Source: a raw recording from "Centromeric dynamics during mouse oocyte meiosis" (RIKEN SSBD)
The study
Confocal time-lapses of mouse oocytes in meiosis, following SUMO (a small protein that is attached to other proteins), PIAS ligases, Sgo2 and PP2A at centromeres, and centromeric cohesion.

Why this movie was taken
It is one recording of a set in which oocytes express tagged SUMO2 or SUMO3, in conjugatable (gg) or non-conjugatable (ga) form, or UBC9, the SUMO-conjugating enzyme. Going by the folder name, this oocyte expresses SUMO2 gg. Green is the tagged SUMO; magenta is not named for this set and is probably H2B-mCherry (chromosomes). No drug or other treatment is stated. It is one of two recordings in the session, probably consecutive parts; the stage at the first frame is not recorded. Each frame is a maximum projection of 10 planes 2.7 µm apart, so depth is lost and objects at different heights can overlap. 112 frames, about 6.62 min apart, 0 to 734.3 min; 4 are missing and black. 0.085 µm per pixel, field 30 µm. Jumps of the whole field are probably microscope re-centring. Smoothed, gamma 0.8, one fixed contrast per channel; bleaching is uncorrected. The recording was not chosen for what it shows and may be uneventful.

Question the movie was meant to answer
Where is tagged, conjugatable SUMO2 relative to the chromosomes, and does its distribution or level change over the recording?

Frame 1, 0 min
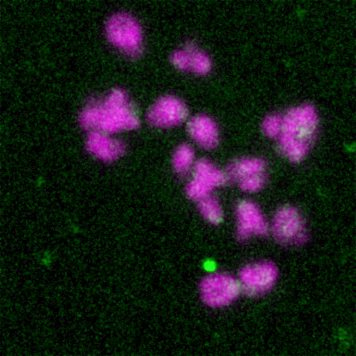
This mouse oocyte is probably in early prometaphase I: its chromatin is condensed into separate, compact bodies, scattered over roughly 25 by 16 µm and not yet gathered on a plate. In meiosis I, 20 bivalents, each a pair of homologues held by crossovers and cohesin, attach to a spindle built without centrosomes. Separase then cleaves arm cohesin so that homologues part, while Sgo2-PP2A protects centromeric cohesin until meiosis II. The presumed H2B label shows fewer than 20 distinct bodies, since several bivalents touch or overlap in projection. The spindle is unlabelled.

UBC9, helped by ligases such as PIAS, attaches SUMO2 to lysines on target proteins, and SUMO proteases remove it. The gg form keeps the C-terminal di-glycine needed for this, so the movie can show where conjugates build up, although free SUMO2 carries the same tag.

Tagged SUMO2 is now faint over the chromosomes, with small enrichments at some ends or edges, such as the tip of one central bivalent. These may be pericentromeres, but no centromere marker confirms it. No SUMO2-filled nucleus is outlined, consistent with nuclear envelope breakdown having occurred. By far the strongest signal is a compact body about 1.1 µm wide beside two bivalents. It is probably a leftover nuclear SUMO body: in the companion recording of this session, which seems to come first, a similar round body survives nuclear envelope breakdown. An aggregate of the tagged protein remains possible.

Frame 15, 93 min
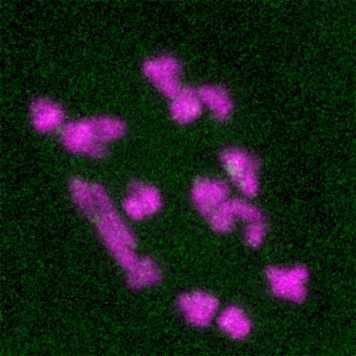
The bivalents are opening out around a growing spindle, consistent with mid-prometaphase I. The central clump loosens, and by 93 min most chromosomes lie around a largely chromatin-free interior. This resembles the prometaphase belt described in mouse oocytes, where bivalents collect around the spindle surface before congressing, although the spindle itself is not labelled here. Several bivalents become more angular or rod-like from about 60 min, probably as microtubules pull on their kinetochores; the longest bar is at least two bivalents lying together. None has visibly separated, and no plate has formed.

Tagged SUMO2 on the chromosomes falls: its excess over nearby cytoplasm drops to less than half of its starting value within the first hour or so. Cytoplasmic SUMO2 rises slightly meanwhile and H2B stays steady, so net deconjugation explains this better than bleaching. Small enrichments at some chromosome ends or contacts recur, but are less distinct by 93 min. The bright SUMO2 body sits apart from the bivalents at 13 min and shrinks gradually. It is dim or out of view at 26 to 33 min, compact again at 40 min, a small spot at 53 min and gone by 66 min. It was therefore not a stable chromosomal structure, and probably dissolved while drifting between imaged planes.

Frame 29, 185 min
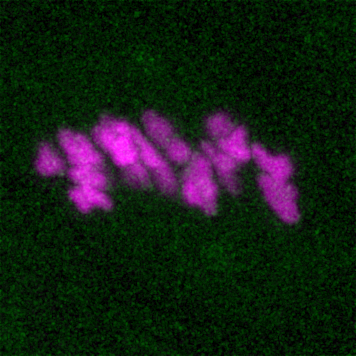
The bivalents are congressing and by 185 min form a loose metaphase I plate, seen roughly edge-on. Those scattered around the open interior draw together from 106 min. Outliers remain on both sides at 172 min, but all visible chromosomes lie within one ragged band, about 22 µm long, at 185 min. Many are stretched side by side across it, as expected if their homologous kinetochores are pulled toward opposite poles while crossovers and arm cohesin resist. Spindle rotation may add to the apparent flattening. No homologues have visibly separated, and the uneven edges suggest that alignment is still being refined. The long bar resolves into parallel bodies at 106 min, confirming that it was more than one bivalent.

SUMO2 marks occasional chromosome ends or surfaces until 172 min, but no distinct focus stands out on the plate. Very faint SUMO2 haze now lies on either side, roughly along the bivalents' tilt. This might be spindle-pole enrichment, but it is close to noise and needs confirmation.

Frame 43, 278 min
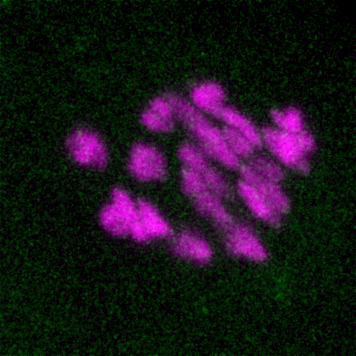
The oocyte is still in meiosis I with its homologues joined, and the 185 min plate was at best provisional. The bivalents tilt into a shared diagonal orientation and stretch into parallel rods from 198 min, clearest at 265 min, as expected when linked homologues are pulled toward opposite poles. They also become staggered along that axis, and by 278 min the rods and compact bodies spread about as far along it as across it. This is not anaphase, since no two separating sets form.

The faint SUMO2 haze now looks more credible: paired patches recur on opposite sides, staying roughly in line with the rods as they turn. They are probably at the spindle poles, though no pole marker confirms this. Their spacing grows from about 17 to 26 µm, so the spindle may be lengthening or swinging into the image plane. Tilt alone therefore explains the chromosome scatter poorly; incomplete or unstable alignment is likelier. SUMO2 on chromosomes remains only weak specks, some at bivalent ends.

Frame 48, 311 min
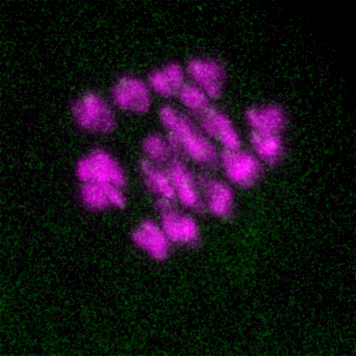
The oocyte remains in meiosis I, and its bivalents are still rearranging on the spindle rather than settling into a tight plate. From 284 to 304 min the central bivalents stay drawn into parallel rods, consistent with homologous kinetochores pulled toward opposite poles, while the compact bivalents on one side close up into an arc. By 311 min that arc and other compact bodies largely surround shorter rods. This could be the spindle axis tilting toward the viewer, so tilt may explain more of the scatter than I allowed at 278 min, but incomplete alignment would look similar. No two chromosome sets separate, so there is no sign that separase has released arm cohesion.

The oocyte edge, absent from earlier frames, now enters the field, and the gap between it and the nearest chromosomes shrinks from about 8 to 6 µm. The spindle is therefore probably nearing the cortex, as it does before polar body formation.

Diffuse SUMO2 persists beyond one end of the rods, on the presumed pole side, and lies closer to the chromosomes at 311 min. Its partner on the opposite side recurs faintly until about 298 min, roughly 25 µm away, but is not clear at 311 min. A weak SUMO2 signal recurs at the tapered tip of the outlying clump, possibly a pericentromere under tension, but without a centromere marker this is a guess.

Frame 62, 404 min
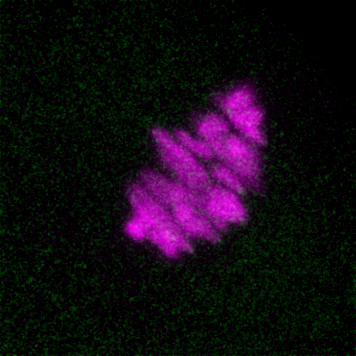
The bivalents have now congressed into the most convincing metaphase I plate so far. Compact bivalents still sit to one side of the central rods at 344 min, but they move in by 357 min, and most of the gathering is done by 370 min. The chromosomes then form a band roughly 16 µm long, seen fairly edge-on, that turns between 390 and 404 min, probably with the spindle. Many bivalents lie parallel across it with tapered ends, as expected under opposing kinetochore pulls. A thin one protrudes at 390 min but no longer stands out at 404 min. No homologues separate, so arm cohesion still appears to hold.

The chromosomes also lie closer to the oocyte edge: the gap narrows from about 6 µm to about 3 µm by 370 min and then holds. This fits spindle migration to the cortex, although the nearest edge in view lies beyond one end of the plate rather than beyond a pole.

Two faint SUMO2 patches at 370 min lie about 30 µm apart, in line with the rods and with the chromosomes midway between them. This strengthens the spindle-pole reading, but they are not distinct at 404 min. The cytoplasmic SUMO2 haze is dimmer than during prometaphase, perhaps through bleaching. On chromosomes, SUMO2 is limited to weak signal at a few pole-facing tips. These tips are probably pericentromeric, since mouse centromeres are near chromosome ends, but the signal is close to noise.

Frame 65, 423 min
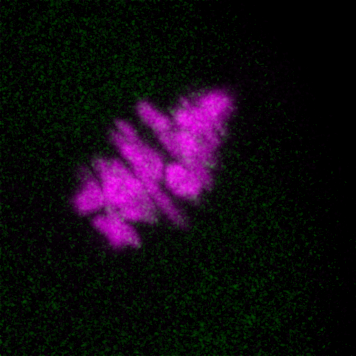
The oocyte is holding at metaphase I: its bivalents keep shuffling within the plate, but the plate itself persists. It stays about 16 µm long throughout. At 410 min a clump at one end stands off from its neighbours, and by 423 min the gap has closed, so this end was probably repositioning rather than failing to align. Several bivalents are again slender, parallel rods across the plate, consistent with opposing kinetochore pulls balanced by crossovers and arm cohesin. The longest rod spans about 10 µm and may be two bivalents overlapping. No two chromosome sets form, so nothing indicates that separase has acted.

Tagged SUMO2 shows a very faint patch on one side at 410 min and a hazier one on the opposite side at 423 min. Each lies roughly 15 µm from the plate along the rods' direction, which fits the 30 µm spacing at 370 min and modestly supports the spindle-pole reading. SUMO2 on chromosomes is still only weak signal at a few bivalent tips and edges, but its excess over the cytoplasm is up by about a third at 423 min while H2B barely changes. This may be the start of a rise, though one frame cannot show it.

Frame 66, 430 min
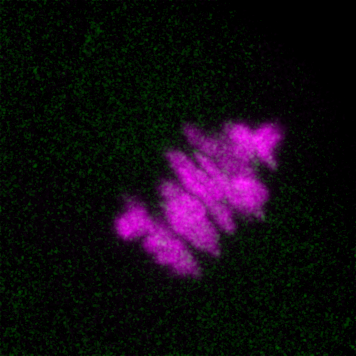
The oocyte is still holding metaphase I, with its bivalents aligned but under tension. The plate keeps its length of about 16 µm and its orientation, while individual bivalents shift within it. Those at one end of the plate become a longer rod parallel to the others, and the central group resolves into several slender rods with tapered ends. This fits homologous kinetochores being pulled toward opposite poles while crossovers and arm cohesin still resist, though rotation of single bivalents could also lengthen their outlines. No two sets move apart, so there is no sign of separase action.

The whole plate moves about 4 to 5 µm as a unit, which could be re-centring or spindle movement, so I would not call it migration toward the cortex.

A faint SUMO2 patch appears about 16 µm from the plate, roughly along the rods' axis. This repeats the earlier spacing and adds modest support for SUMO2 at a spindle pole; the opposite pole would lie near or beyond the field edge. SUMO2 at bivalent tips remains near noise.

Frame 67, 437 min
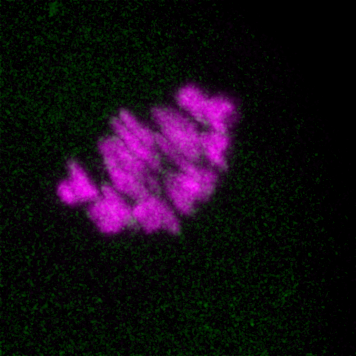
The oocyte may be starting anaphase I, although one frame cannot prove it. The plate keeps its length of about 16 to 17 µm, but its middle opens within a single interval. Several rods that spanned it at 430 min give way to two uneven rows of chromatin facing opposite poles, with a darker gap between some of them and bridges elsewhere. This is what early homologue separation would look like, with separase cutting arm cohesin while centromeric cohesin is still protected. Against it, the chromosomes reach no farther along the spindle axis (still about 11 µm), so bivalents shuffling or rotating could produce the same gap. Continued widening would decide it.

The faint SUMO2 patch beyond one face of the plate moves with the chromosomes and stays about 15 µm away, so it probably belongs to the spindle pole rather than to background. Very weak SUMO2 signal also shows in the central gaps, but it is near noise and not yet evidence of midzone enrichment.

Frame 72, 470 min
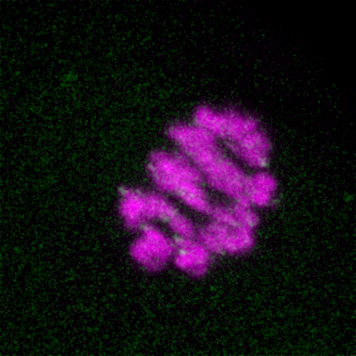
The oocyte is still in metaphase I, and the possible anaphase onset I raised at 437 min was wrong. Its central gap does not widen. Rods again bridge much of the plate by 443 min, chromatin fills most of the middle at 456 min, and several long, continuous rods lie parallel across it at 470 min. In other mouse oocytes, homologues separate clearly within tens of minutes, so the bivalents were probably sliding or rotating under opposing kinetochore pulls while arm cohesin and crossovers held. The clearer spaces at 470 min lie between neighbouring rods, not across them.

Tagged SUMO2 now marks several bivalent tips and edges, slightly more distinctly than before, including tips facing opposite poles. This fits pericentromeric conjugates, but the signal remains weak, some of it lies between bivalents, and no marker identifies centromeres. A faint SUMO2 patch recurs about 14 to 17 µm from the plate at 456 and 470 min, roughly in line with the rods, again supporting a spindle pole. A weaker patch on the other side is off that axis.

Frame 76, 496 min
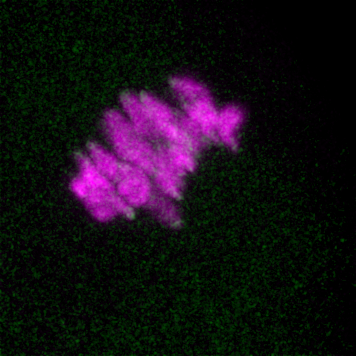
The oocyte is still in metaphase I, and its bivalents now look more uniformly stretched between the two poles. The open spaces among the rods have largely closed by 483 min, and by 496 min slender, tapered bivalents lie side by side across a plate about 15 µm long, as expected when homologous kinetochores are pulled apart while crossovers and arm cohesin hold. A thin bivalent, or part of one, protrudes from one face from 483 min. No homologue sets separate. The plate turns slightly, probably with the spindle.

Tagged SUMO2 now caps several tips on both faces, including the protruding one. Its repetition at pole-facing ends makes pericentromeric enrichment the best reading and noise less likely. Its level on chromosomes is also climbing: relative to nearby cytoplasm it is now more than twice that of about 90 min ago, with H2B up by less than a tenth and cytoplasmic SUMO2 up only slightly. Better alignment may help the caps stand out, but net conjugation or recruitment is probably rising too.

The presumed pole patch stays about 15 µm from the plate until 490 min. At 496 min no patch is distinct, because its usual position lies beyond the field edge.

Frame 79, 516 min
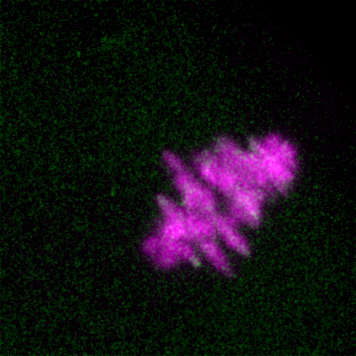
The oocyte is still in metaphase I, with its bivalents stretched along the spindle axis and shifting relative to their neighbours. By 503 min the chromosome group at one end of the plate stands apart from the central rods. By 516 min that gap is largely bridged, and another lies on the far side of the central rods. Both gaps run pole to pole, between bivalents, so they fit kinetochore-driven jostling rather than homologue separation. Thin, tapered ends protrude from both faces, consistent with opposing pulls resisted by arm cohesin and crossovers.

The plate and presumed pole patch of SUMO2 shift together by several micrometres between 509 and 516 min, through spindle movement or re-centring. The patch is 15 to 17 µm from the plate's centre and close to the rods' axis, so plate and presumed pole keep their spacing.

SUMO2 still caps some tips on both faces, though individual caps vary in clarity between frames. Pericentromeric enrichment remains the best reading. The chromosomal level keeps edging up, by about a fifth from 496 to 516 min, while H2B is unchanged.

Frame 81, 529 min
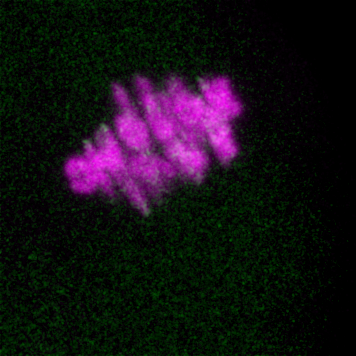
The oocyte is still holding metaphase I, with its bivalents being repositioned along the plate while their homologues stay joined. At 523 min the group at one end again stands apart from the central rods, with a pole-to-pole gap between them. By 529 min it is partly bridged, as expected if kinetochore pulls jostle neighbouring bivalents. The plate turns by roughly 10 to 15°, probably with the spindle.

By 529 min several bivalents show thick bodies drawn out into thin tips, and some thick bodies are staggered toward opposite poles. This could precede homologue separation, but the chromosomes still span only about 11 µm pole to pole, and a similar arrangement at 437 min was a false alarm. Widening would be needed to infer separase action.

SUMO2 still caps several tips on both faces, with no clear change in level, which fits pericentromeric enrichment. The presumed pole patch is barely visible at 523 min, about 16 µm from the plate. The whole-field shift then probably carries its expected position out of view, so its absence at 529 min does not mean that it was lost.

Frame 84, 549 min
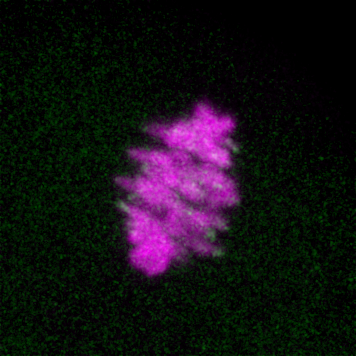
The metaphase I spindle is probably turning as a unit, carrying still-joined bivalents with it. The plate swings by roughly 40° over 20 min, mostly after 536 min, and the rods turn the same way by at least 30°. This fits spindle rotation, though the whole oocyte rolling would look similar. The group at one end of the plate stands out at 536 min and is drawn back in by 542 min, so bivalents also keep shifting individually. At 549 min chromosomes still span only about 10 to 11 µm pole to pole, so the staggered arrangement at 529 min was not early anaphase, and nothing indicates separase action.

Tagged SUMO2 still caps tapered tips on both faces throughout the turn, which supports attachment to bivalent ends, probably at pericentromeres. Small SUMO2 spots also lie within the plate; these may be overlapping bivalent ends or conjugates elsewhere on chromosomes. The chromosomal signal rises by about a third, while H2B and cytoplasmic SUMO2 barely change, so more SUMO2 is probably being conjugated or recruited there. No distinct pole patch is visible.

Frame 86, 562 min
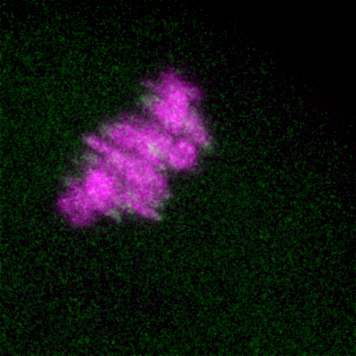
The plate now swings back part of the way, still carrying joined bivalents. It turns by about 20° in the opposite sense to the previous swing, nearly all by 556 min, and the rods lean back the same way. Such rocking fits a metaphase I spindle that is not firmly anchored. The plate stays about 15 µm long and no homologue sets separate, so nothing indicates separase action.

Individual bivalents keep being jostled. By 562 min a pole-to-pole gap again sets the group at one end apart from the central rods, and a round body about 2 µm across stands out at one face beside it. This is probably a bivalent turned end-on or displaced from the plate.

From 556 to 562 min the chromosomes shift 4 to 5 µm in the field, but the gap to the oocyte edge hardly changes, so this was re-centring rather than spindle migration.

SUMO2 still caps tips on both faces, consistent with pericentromeric enrichment, and a small spot persists within the plate. The signal on chromosomes is still edging up, by about a tenth, as cytoplasmic SUMO2 also begins to rise. No pole patch is distinct.

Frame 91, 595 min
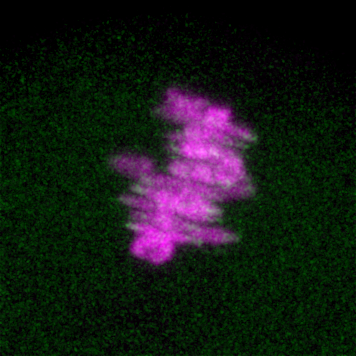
The oocyte is still in metaphase I, and its joined bivalents keep turning together, now in the opposite sense again. The plate swings by about 20° and the rods by a similar amount. The oocyte edge, where cytoplasmic SUMO2 haze ends, turns the same way and stays roughly 4 to 6 µm from the nearest chromatin, so the whole oocyte probably rolled rather than the spindle alone turning. The chromosomes do not move closer to that cortex in this interval.

Within the plate, bivalents keep shifting individually. The round body of 562 min is no longer distinct by 569 min. One tapered bivalent protrudes from that face from 576 to 589 min and lies closer to its neighbours at 595 min, when a blunt body stands out on the opposite face. This fits unequal kinetochore pulls on single bivalents, not homologue separation, since rods still cross the plate.

SUMO2 caps still mark tips on both faces, including the protruding one, supporting pericentromeric enrichment. The chromosomal signal levels off at roughly four times its level near 404 min, and SUMO2 stays richer relative to H2B at the tips than in the middle of the plate.

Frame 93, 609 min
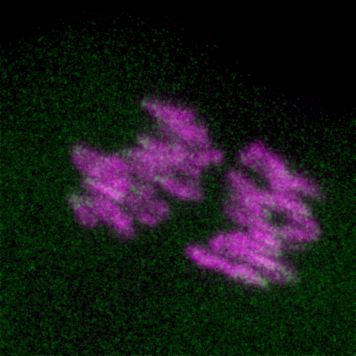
The oocyte enters anaphase I: homologues part and move toward opposite poles, implying that the APC/C has activated separase and that arm cohesin has been cleaved. At 602 min most bivalents still form one plate, but two short bodies lie about 16 µm apart on opposite sides, roughly along the rods' axis. They may be homologues of one bivalent that separated early, or unrelated chromosomes; the body already protruding at 595 min is probably one of them. By 609 min the plate has split into two sets with centres about 10 to 11 µm apart, so the main separation took less than 7 min. Unlike the false alarm at 437 min, the pole-to-pole span has grown from about 11 to roughly 20 µm.

Chromosomes now form slanted rods with arms trailing inward. Weak SUMO2 persists at several leading tips, as expected for pericentromeres pulled poleward, so conjugates there are probably not all lost at onset. No midzone enrichment is evident. Sister separation cannot be judged here.

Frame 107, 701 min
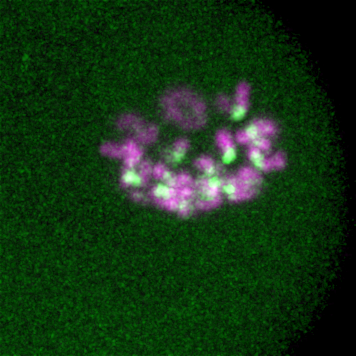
The oocyte completes anaphase I, begins to form its first polar body and probably enters meiosis II. The homologue sets are about 17 µm apart at 615 min and more than 20 µm apart at 622 min, when one is leaving the field. The oocyte edge is drawn inward between them from 615 min, and by 628 min a dark cleft lies beyond the remaining set, with cytoplasm on its far side. This is probably the cleavage furrow; its final closure is not seen. The set that stays in view lies in the larger cytoplasm, so it is probably the oocyte's own. It compacts by 642 min, as in telophase, stays clumped through 668 min, then opens. By 701 min short chromosomes spread in an arc about 15 µm wide, consistent with dyads in a new prometaphase. No SUMO2-filled nucleus re-forms.

Tagged SUMO2 lines the mass's inward face until 668 min, probably the poleward pericentromeres, while rising steadily, then concentrates into bright foci by 681 min. At 701 min foci cap one end of several chromosomes, fitting pericentromeres. Cytoplasmic SUMO2 also rises, but the foci far exceed it, so local conjugation or recruitment is likely. The chromatin ring seen from 681 min bears a focus at 681 and 695 min.

A few SUMO2 specks lie midway between the sets at 622 min. From 655 to 681 min a very bright SUMO2 body without H2B, about 6 µm long, sits just outside the oocyte edge on the polar body side. It may be a midbody remnant, which can persist between egg and polar body (PMC10654508), or polar body material.

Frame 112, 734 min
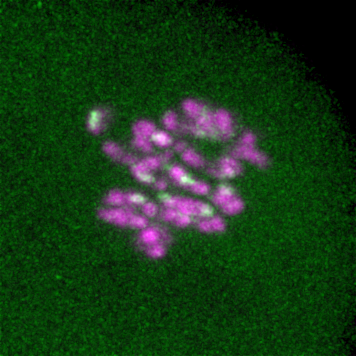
The oocyte is probably in prometaphase II, with a spindle orienting its dyads but no compact metaphase II plate yet. At 708 min the chromosomes ring a chromatin-free interior; by 714 min this breaks open, and from 721 min many lie as parallel rods, still spread over about 15 by 13 µm at 734 min. One remains well outside the group. Several rods now carry SUMO2 near their middle, as expected if sister pericentromeres face opposite poles and their arms trail outward on either side. No sister sets separate. The ring of 701 min resolves by 708 min into a chromatin loop with weak SUMO2 at one end, so it was probably ordinary chromosomes.

SUMO2 foci weaken steadily from 701 min and level off by about 728 min at less than half their brightness, while cytoplasmic signal changes little. The late peak was therefore transient, probably through deconjugation or redistribution as dyads oriented, though orientation and depth may contribute. Over the recording, SUMO2 on chromosomes falls in early prometaphase I, stays low until about 410 min, climbs roughly fourfold during metaphase I, then peaks in bright foci after anaphase I and fades again.

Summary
In meiosis I, arm cohesin and crossovers hold homologues together while a spindle without centrosomes pulls them toward opposite poles. Separase then frees the homologues, while protected centromeric cohesin keeps sisters paired for meiosis II. UBC9 and SUMO ligases attach SUMO2 to proteins, and proteases remove it.

This oocyte begins with scattered, condensed bivalents (0 min, probably prometaphase I), which surround a chromatin-free interior by 93 min. A plate at 185 min proves provisional. From about 280 min the oocyte edge comes into view and the chromosomes approach it, to within about 3 µm by 370 min, probably as the spindle migrates. A firmer plate forms by 370–404 min and lasts about 200 min, while bivalents jostle and the plate rocks back and forth, at times probably with the whole oocyte. An apparent split at 437 min is a false alarm. Anaphase I occurs between 602 and 609 min, implying separase activation. The cortex folds in between the sets from 615 min and a cleft is present by 628 min, so polar body formation is under way, although its completion lies out of view. One compact chromosome set remains at 642 min and opens by 688 min without a visible SUMO2-filled nucleus. By 734 min the chromosomes, probably dyads, are oriented but not tightly aligned, consistent with prometaphase II.

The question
Yes, both distribution and level change. SUMO2 marks some bivalent ends at 0 min, then its excess on chromosomes falls to less than half within about an hour and stays low until about 410 min. From 423 to 595 min it climbs roughly fourfold while H2B changes little, capping tips on both plate faces. After anaphase I it rises again into bright foci at chromosome ends, highest at 688–695 min, and by 728–734 min the foci are less than half as bright, some near the middle of rods. Pericentromeres are the likeliest site, but no centromere marker confirms this. Cytoplasmic signal also rises late, so depth or expression may contribute. A sibling SUMO2 gg oocyte repeats the rise after anaphase I and the fade, with much less metaphase I signal. A non-conjugatable SUMO3 oocyte shows no clear chromosome enrichment even as its cytoplasm brightens severalfold, which favours conjugates. It is a different isoform, so the test is not matched.

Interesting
1. SUMO2 on chromosomes builds up through metaphase I, peaks after anaphase I, then fades as dyads orient. Loss of kinetochore tension alone does not explain this, because the signal also rises on stretched bivalents and falls in prometaphase I. The balance of ligase and protease activity may change with the cell cycle. The rise is fairly certain, its cause unknown. Tests: compare SUMO2 gg with SUMO2 ga, add a centromere marker, and release tension with nocodazole or inhibit SUMO conjugation at each stage.

2. Faint SUMO2 patches recur about 15 µm from the plate, including a pair about 30 µm apart on opposite sides at 370 min. They may be conjugates at spindle poles. Moderate confidence, because they are intermittent and faint. Test: co-image pericentrin and tubulin.

3. At 655–681 min a very bright SUMO2 body without H2B sits outside the oocyte edge on the polar body side, and the sibling oocyte shows a similar one. It may be a midbody remnant or polar body material. Its presence is certain, its identity a guess. Test: co-image MKLP1 and a membrane marker.

4. At 602 min, two bodies lie about 16 µm apart while most bivalents remain in the plate. One bivalent may have separated early, risking aneuploidy. Low confidence, because the pair could be unrelated. Test: track kinetochores in 3D at shorter intervals and count chromosomes in the resulting egg.

